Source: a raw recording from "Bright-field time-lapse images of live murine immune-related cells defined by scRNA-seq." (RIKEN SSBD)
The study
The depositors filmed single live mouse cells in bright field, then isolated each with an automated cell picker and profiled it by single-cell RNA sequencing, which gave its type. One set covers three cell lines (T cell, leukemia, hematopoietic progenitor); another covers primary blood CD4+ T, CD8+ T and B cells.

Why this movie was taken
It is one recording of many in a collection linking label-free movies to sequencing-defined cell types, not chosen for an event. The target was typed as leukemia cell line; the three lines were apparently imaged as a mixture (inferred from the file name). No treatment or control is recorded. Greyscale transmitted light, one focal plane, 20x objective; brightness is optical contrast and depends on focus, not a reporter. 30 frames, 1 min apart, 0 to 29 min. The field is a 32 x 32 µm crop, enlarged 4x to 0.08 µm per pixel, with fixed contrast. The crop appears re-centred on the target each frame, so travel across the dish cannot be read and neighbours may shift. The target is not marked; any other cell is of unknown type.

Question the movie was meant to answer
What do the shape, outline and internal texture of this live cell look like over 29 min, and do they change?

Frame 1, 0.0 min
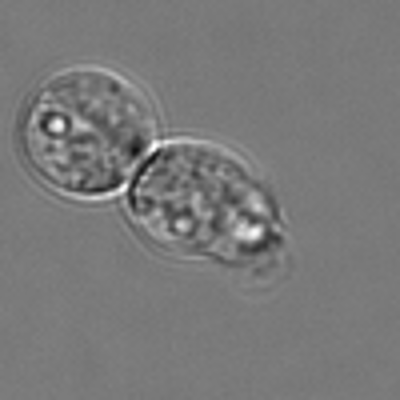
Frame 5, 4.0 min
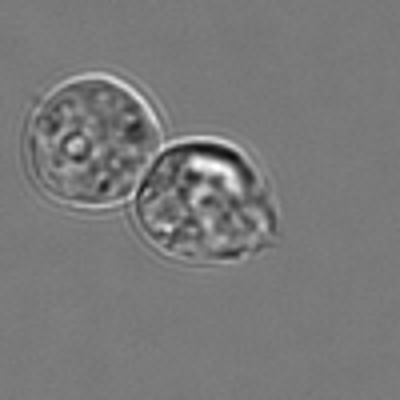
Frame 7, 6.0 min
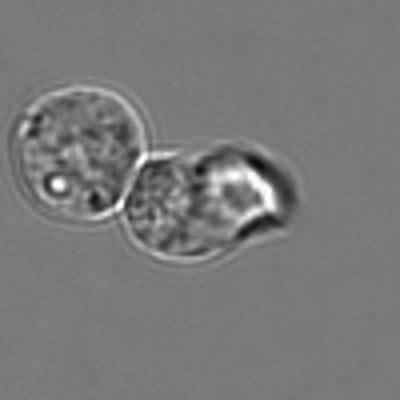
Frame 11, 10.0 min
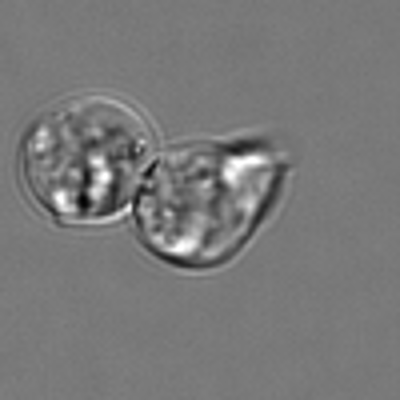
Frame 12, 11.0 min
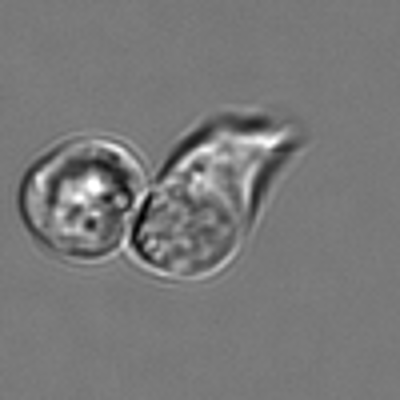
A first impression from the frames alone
The partner's inclusion appears to travel halfway round the cell to the contact before the partner's first clear protrusion. Seen: from 0 to 3 min the bright inclusion lies on the side away from the target. It is below the cell centre at 5-6 min, on the contact side by 7 min, and close to the contact by 8-9 min. It stays mostly about 3 µm from the cell centre, so the path is an arc. Much of the turn falls between 6 and 7 min. An inclusion that is probably the same one then stays near the contact for most of 8-25 min, while obvious partner protrusion starts only at 12-13 min. Inference: the order fits internal or cortical reorientation toward the contact that sets a rear before a front forms. It also fits rolling of a loosely held round cell that then locks. Immune cells elsewhere reorient organelles toward contacts, but this body is unidentified. The notes treat the early moves as small separate shifts and do not link them to the later polarity.

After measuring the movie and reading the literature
Granule swings to the touching side before protrusion
In one pair of touching mouse blood cells, a bright granule in one cell moved within nine minutes from its far side to the side touching the other, one to four minutes before that cell began to protrude, but a single pair filmed once a minute cannot show whether the cell rolled, shuffled its contents by chance or turned them toward its neighbour.

What cannot be tested comes first. Whether contact attracts the inclusion needs many pairs, fast z-stacks and stains; this is 1 inclusion in 1 pair, and 0 of 5 other movies opened has a comparable pair. The rolling test was run and is inconclusive.

The movement itself is seen. One touching cell already protrudes away from the contact; the partner starts round. A bright inclusion in the partner is the top template hit in 10 of 10 frames at 0-9 min, though narrowly at 4 and 8 min, and patches match in both directions across the largest jump, at 6-7 min (r 0.95, 0.96). Relative to the partner's own centre and contact, it goes from -174 deg to +11 deg, and from about 8 to 2-3 um from the contact. Crop re-centring cannot produce that; projection from a single focal plane does limit what path can be inferred.

Three parts of the claim weaken. The path passes 0.8 um from the centre at 4 min with a contrast change, so it is not a simple arc. Identity after 9 min is uncertain: a seed-free search agrees with hand-seeded positions in only 6 of 10 frames at 10-19 min, the ring is mostly narrower from 14 min, and a bright body near the contact has moved away at 26-28 min. And out-of-focus activity in the partner begins at 10-11 min, leaving a lead of 1-4 min.

Cause is untested. Rigid in-plane rolling is doubtful at 6-7 min, as a dark granule seems to be overtaken, but that granule's reverse match failed; a weak shared turn in the same sense appears in 2 of 9 steps. Synthetic turns are recovered, yet real granules mostly rearrange within a minute. Undirected motion reaches the contact by 8-9 min in 11-20% of null runs; net turn (3%) and long residence (0.5%) fit it less well, but the null is post hoc. In plate3_75, an inclusion crosses its cell in 4-5 min with no partner cell. I infer ordinary intracellular motion, then retention at the rear once the partner becomes motile.

No source paper was found. Nearest opened work is centrosome reorientation to T-cell synapses within minutes; progenitors orient to stroma while two AML lines are random, and endo-lysosomes gather at the T-cell rear. Only the order, in one pair with an unidentified body, was not found in print; it establishes nothing general.

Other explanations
1. Rolling of a loosely held round cell that then locks (about 25%). FOR: shared granule turn of +30 deg at 7-8 min (r 0.42 v maximum 0.41 of 28 mismatched pairs) and +15 deg at 4-5 min (p 0.04), same sense as the inclusion (+50, +37); 2 of 9 steps, neither surviving correction for nine. AGAINST: at 6-7 min a dark granule goes from -67 to -88 deg (r 0.88) while the inclusion goes from -117 to -41, so it would be overtaken; identity of the granule is not certain, and its reverse match failed (frame 8 to 7 best hits lie elsewhere, r 0.86). LIMIT: synthetic 70 deg turns recovered within 2 deg (4 of 4), but 7 of 9 real steps match no better than mismatched frames; out-of-plane rolling untested. Neither shown nor excluded.
2. Contact-directed reorientation that sets the rear before the front (about 12%). FOR: order, one-way turn, minutes timescale. AGAINST: n = 1; unidentified body; contact predates the movie; path dips to the centre; lead 1-4 min; departs later; similar crossing without a partner cell in plate3_75.
3. Two inclusions swapping focus: about 5% before 9 min; perhaps 35% across 9-14 min, which would break the docking part only. FOR: not detected at the contact at 10 min, narrower ring later. AGAINST: reciprocal match at 6-7 min.
4. Display or processing. Re-centring and drift are excluded for the angle, measured from the partner's own centre and contact in each frame. The single focal plane is not excluded: a 3D move or roll over the top projects as an arc or centre crossing, and blur can hide or change an inclusion. No averaging or dropped frames are recorded; 1-min sampling hides steps between frames. Bicubic enlargement cannot create a several-um displacement.

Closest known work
Nearest opened: PMC3459186 (passages), review of centrosome reorientation to the T-cell synapse carrying Golgi and vesicles, typically within 5 min of receptor stimulation, under 3 min in photoactivation assays. Same: internal bodies reach a contact in minutes. Differs: antigen signal, labelled organelle, synapse not rear. What is left as new: only the order (inclusion at contact, then first free-side protrusion) in one plain doublet, cause unknown.
PMC12238381 (opened in passages): healthy progenitors orient the centrosome to stromal contact after 24 h in microwells; AML lines MOLM-14 and NOMO-1 polarise randomly. Same: non-adherent blood cells in doublets, organelle position v contact. Differs: fixed endpoint, stromal partner, human; no order relative to protrusion in passages read. The random AML result speaks against targeting if the partner is leukemic, but its type is unknown.
PMC13503823 (opened in passages): endo-lysosomes gather at the uropod of chemokine-polarised mouse CD8 T cells. Same: granules at the rear. Differs: labelled, no partner cell in passages read.
Not opened, abstracts only: PMC5863766, rear- v front-driven start of migration; PMC4197085, constant MTOC repositioning in migrating leukocytes.

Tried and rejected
Polar registration at 1-min lag: validated on synthetic turns, but real granule texture decorrelates, so mostly uninformative. Landmarks at upper left and right gave no usable match; the dark bottom granule's reverse match failed. First plate3_75 tracker locked on the rim and was discarded; a second, checked by overlay, was used only where right. Seed-free late search disagreed with hand seeds in 4 of 10 frames. Contact midpoint failed at 29 min. The random-sign null is post hoc.

